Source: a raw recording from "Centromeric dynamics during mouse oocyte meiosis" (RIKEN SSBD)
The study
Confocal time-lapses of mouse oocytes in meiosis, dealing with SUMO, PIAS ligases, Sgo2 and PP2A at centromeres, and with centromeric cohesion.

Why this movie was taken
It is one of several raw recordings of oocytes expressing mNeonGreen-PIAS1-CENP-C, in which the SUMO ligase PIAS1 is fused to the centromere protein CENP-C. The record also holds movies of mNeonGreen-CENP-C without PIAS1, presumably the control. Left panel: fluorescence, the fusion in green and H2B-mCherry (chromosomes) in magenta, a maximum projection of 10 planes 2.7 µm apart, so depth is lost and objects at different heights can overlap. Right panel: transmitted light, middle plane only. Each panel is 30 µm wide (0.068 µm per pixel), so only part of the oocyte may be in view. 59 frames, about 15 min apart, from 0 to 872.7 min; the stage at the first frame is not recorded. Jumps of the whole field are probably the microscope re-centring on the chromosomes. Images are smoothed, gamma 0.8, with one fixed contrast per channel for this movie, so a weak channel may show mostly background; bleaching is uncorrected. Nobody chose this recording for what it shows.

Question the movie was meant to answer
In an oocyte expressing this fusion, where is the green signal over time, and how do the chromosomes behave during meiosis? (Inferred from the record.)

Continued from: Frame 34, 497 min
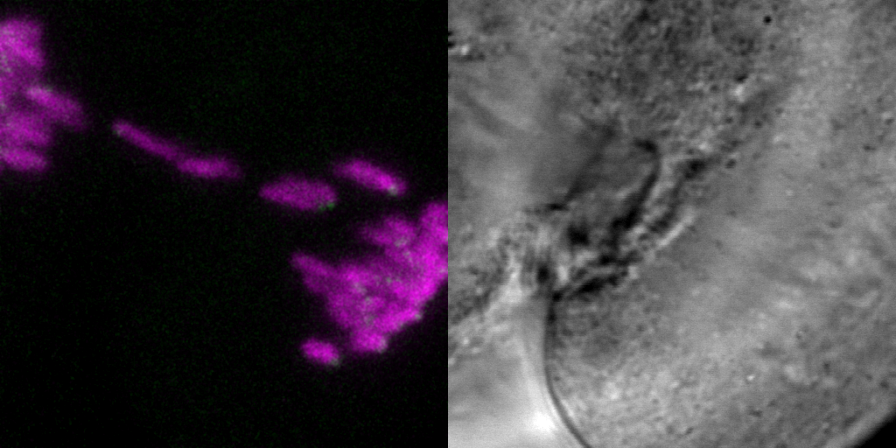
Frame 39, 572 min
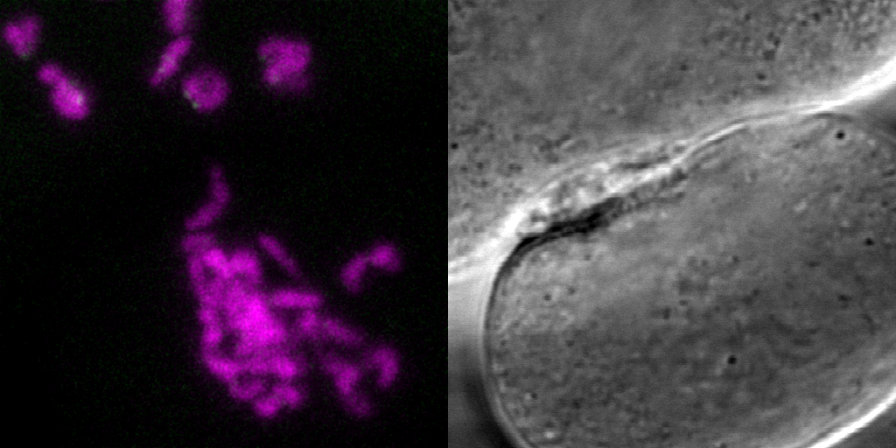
The oocyte has finished anaphase I and is apparently completing cytokinesis, moving toward meiosis II without rebuilding nuclei: chromosomes on both sides stay condensed. The folded cleft narrows to a smooth double border by 557-572 min. The rounder compartment is probably a first polar body. It spans about 30 µm, but a CENP-C control oocyte from the same day forms a bulge about as wide just after anaphase, so this width alone does not show a misplaced spindle. The field cuts the compartment off, and abscission cannot be judged.

The slender laggard resolves by 512 min into two rods. One, with PIAS1-CENP-C at its leading end, later lies near the far set, while the other apparently stays by the border. This fits a late-separating homologue pair, or two overlapping chromosomes.

The rounder compartment's chromosomes form a tight mass until 542 min, loosen from 557 min, and by 572 min scatter as thin, bent bodies with barely visible foci. They could be single chromatids or paired sisters with opened arms. Across the border, compact bodies spread apart with foci still visible, perhaps entering prometaphase II; their sister pairing remains unresolved.

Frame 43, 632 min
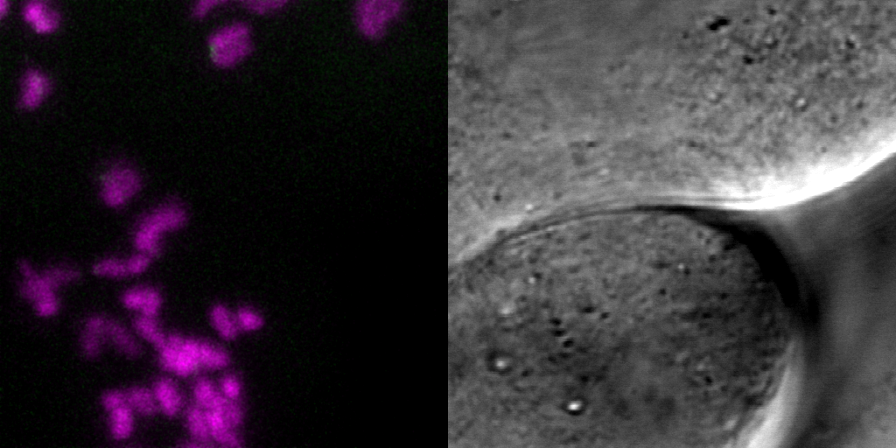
The two compartments stay in an M phase-like state after division, as neither chromosome set decondenses or rebuilds a nucleus, suggesting that Cdk1 activity has recovered or persisted. The folded membrane between them persists through 602 min, then flattens into a thin, smooth border by 632 min. This fits furrow remnants being cleared after ingression, though a focus change could contribute and abscission remains unproven.

The large, probable polar body's chromosomes briefly draw closer at 587 min, then loosen into short, lobed bodies strung over at least 17 µm, with no plate. One elongated outlier becomes clearly two-lobed by 632 min. It could be a sister pair opening, but bending or overlap would look alike, and PIAS1-CENP-C is too faint there to show the centromeres.

Across the border, the visible chromosomes remain scattered, with a few weak foci and no metaphase II plate, although the field cuts off this set. One rounded body lies close to the border, perhaps a laggard from anaphase.

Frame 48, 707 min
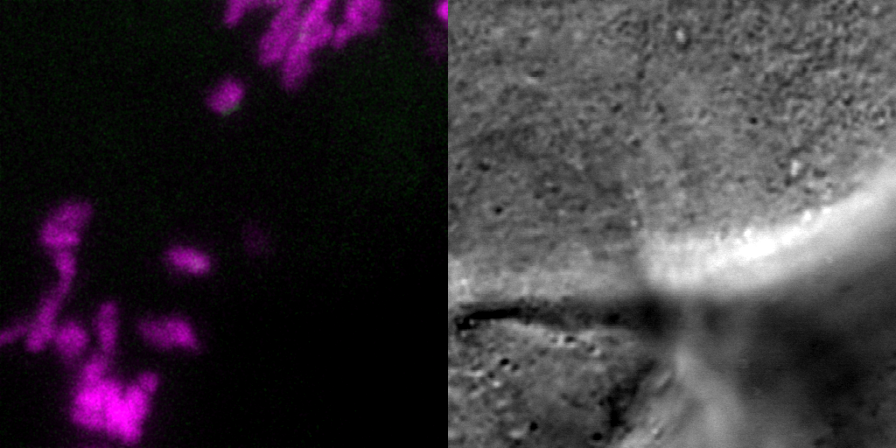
Both compartments remain M phase-like, with chromosomes condensed, but the oocyte's set is now more ordered. By 707 min several rods lie side by side, unlike the scattered bodies seen earlier, which fits chromosomes being organised on a meiosis II spindle. A field shift brought more of this set into view, so when it formed is uncertain, and the field edge hides whether it is a plate. PIAS1-CENP-C is too weak to judge sister pairing.

In the probable polar body, chromosomes draw into a dense clump while a lobed body stays linked to it by a thin, chain-like tail. From 662 min this body reaches across the border in projection, and by 707 min its head overlies the oocyte side. It could be chromatin trapped by the furrow, or chromosomes touching end to end beneath a tilted border.

The polar body's section shrinks and a dark gap opens beside the oocyte. Rotation or real shrinkage is possible, but the blurred oocyte edge points to a focus change. Abscission remains unproven.

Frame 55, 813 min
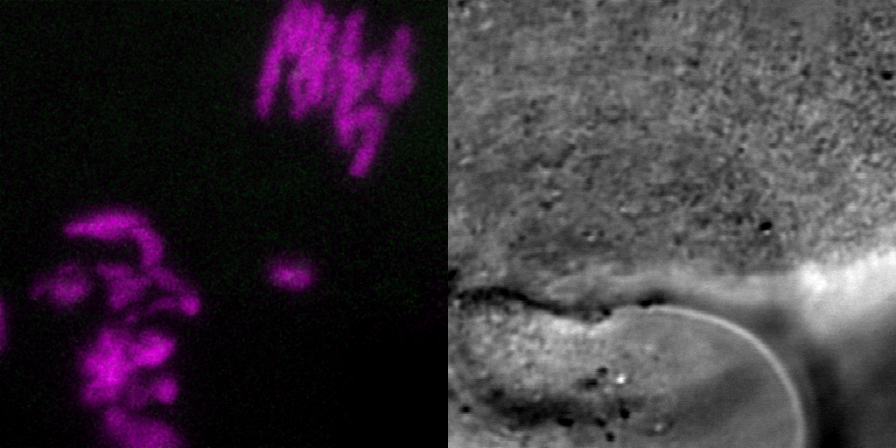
The oocyte is holding its chromosomes in an ordered array, probably on a meiosis II spindle, but not in a tidy plate. Its rods keep one common direction throughout and tilt together, as expected of chromosomes carried by a turning spindle. With more of the set in view by 813 min, they form a staggered row about 10 µm wide, some hanging toward the border. PIAS1-CENP-C is no longer visible, so neither paired sisters nor single chromatids can be excluded.

One small body beside this set at 707 min, with a faint focus facing the border, apparently moves about 8 µm away by 737 min and does not rejoin. Kinetochore-led movement on an unbalanced attachment is plausible, perhaps by a single chromatid.

In the probable polar body, the clump loosens and the chain-like tail curls up, arguing against a taut chromatin bridge. A smooth, organelle-poor dome with a sharp rim now continues from its granular part, possibly a bleb or another focal level, so the shrinkage I noted at 707 min was probably not real.

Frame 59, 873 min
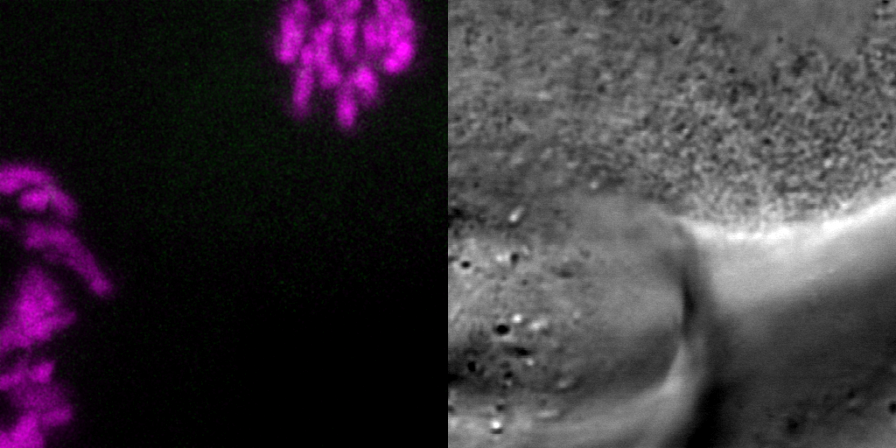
The oocyte ends the movie with its chromosomes still held on what is probably a meiosis II spindle, with no coordinated anaphase II. From 828 min transmitted light shows a smooth, organelle-poor zone over the array and moving with it, as expected of a spindle excluding organelles. The parallel rods swing, shorten to rounded or paired lobes at 858 min and lengthen by 873 min, so the spindle probably tilts and turns. The lobes could be sister pairs or single chromatids in series, since PIAS1-CENP-C no longer marks the centromeres.

Attachments may still be unbalanced. At 828 min, a string of bodies reaches from the array almost to the lone body; it has largely shortened by 843 min. The lone body then moves away, lying beside the polar body's chromosomes in projection by 858 min, and is not identifiable at 873 min. Whether it crosses the border is unclear.

The polar body's chromosomes stay condensed and disordered. Its border blurs, more likely through focus than fusion.

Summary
A mouse oocyte leaves prophase arrest when Cdk1 dissolves its nucleus. A spindle must then orient homologous kinetochores toward opposite poles before separase cuts arm cohesin. Here the envelope breaks down between 30 and 45 min, and clustered centromeres separate into many small foci as chromosomes condense by 75 min. Bivalents scatter, then begin sharing an axis at 181–196 min, probably on an increasingly bipolar spindle. They form an imperfect plate around 286–331 min. From 346 min the group opens into a round field about 18 µm across, most likely because the spindle tilts and shows the plate from its face, almost fully at 451 min. A few bivalents may still be misaligned.

About 20 bodies remain at 466 min. Anaphase I is under way by 481 min, roughly 7 h after envelope breakdown, and laggards trail between the sets at 497 min. The oocyte divides into two compartments, one probably a polar body. Neither rebuilds a nucleus, and the oocyte's chromosomes end in an ordered array, probably on a meiosis II spindle, without coordinated anaphase II.

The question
The movie answers this partly. PIAS1-CENP-C starts in a few clustered nuclear foci beside dense chromatin (0 min), with a diffuse pool that disappears at envelope breakdown. It then marks chromosome ends, most clearly at 75–301 min. Foci are faint by 406 min, sparse through anaphase (481–497 min) and invisible on the late array by 813 min. A CENP-C control from the same day keeps readable foci in meiosis II, but expression and display contrast differ, so bleaching and true loss cannot be distinguished.

Bivalents align, are seen increasingly end-on (346–466 min), then segregate with laggards (481–497 min). Wholesale homologue separation before anaphase is unlikely, but sister-centromere cohesion remains unresolved afterwards. One oocyte beside a few controls cannot show that the fusion causes any defect.

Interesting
1. The plate seems to disperse about two hours before anaphase, but rods shorten reversibly, the group becomes round, and a CENP-C control passes through the same array before dividing. A tilting spindle is therefore likelier than failed congression; confidence is fairly high, though small misalignments would be hidden. Full z-stacks with a spindle marker would measure alignment along the true axis.

2. A V-shaped body with foci at its apex (421–466 min) could be a homologue released early with opened arms; a lone body leaving the later array (707–858 min) could be a single chromatid. Confidence is low, because chiasma position and overlap could mimic the first, and centromeres are unreadable for most of the second. Full z-stacks, Rec8 staining and chromosome spreads with centromere counts would test both.

3. The late array (767–873 min) is a set of strikingly parallel rods staggered along the spindle axis. A second fusion oocyte also forms parallel rods, while same-day control chromosomes look stubbier and less aligned. Lost or altered sister cohesion is one guess; the sample is tiny. Compare CENP-C and ligase-dead PIAS1 fusions, counting centromeres and sister pairs.

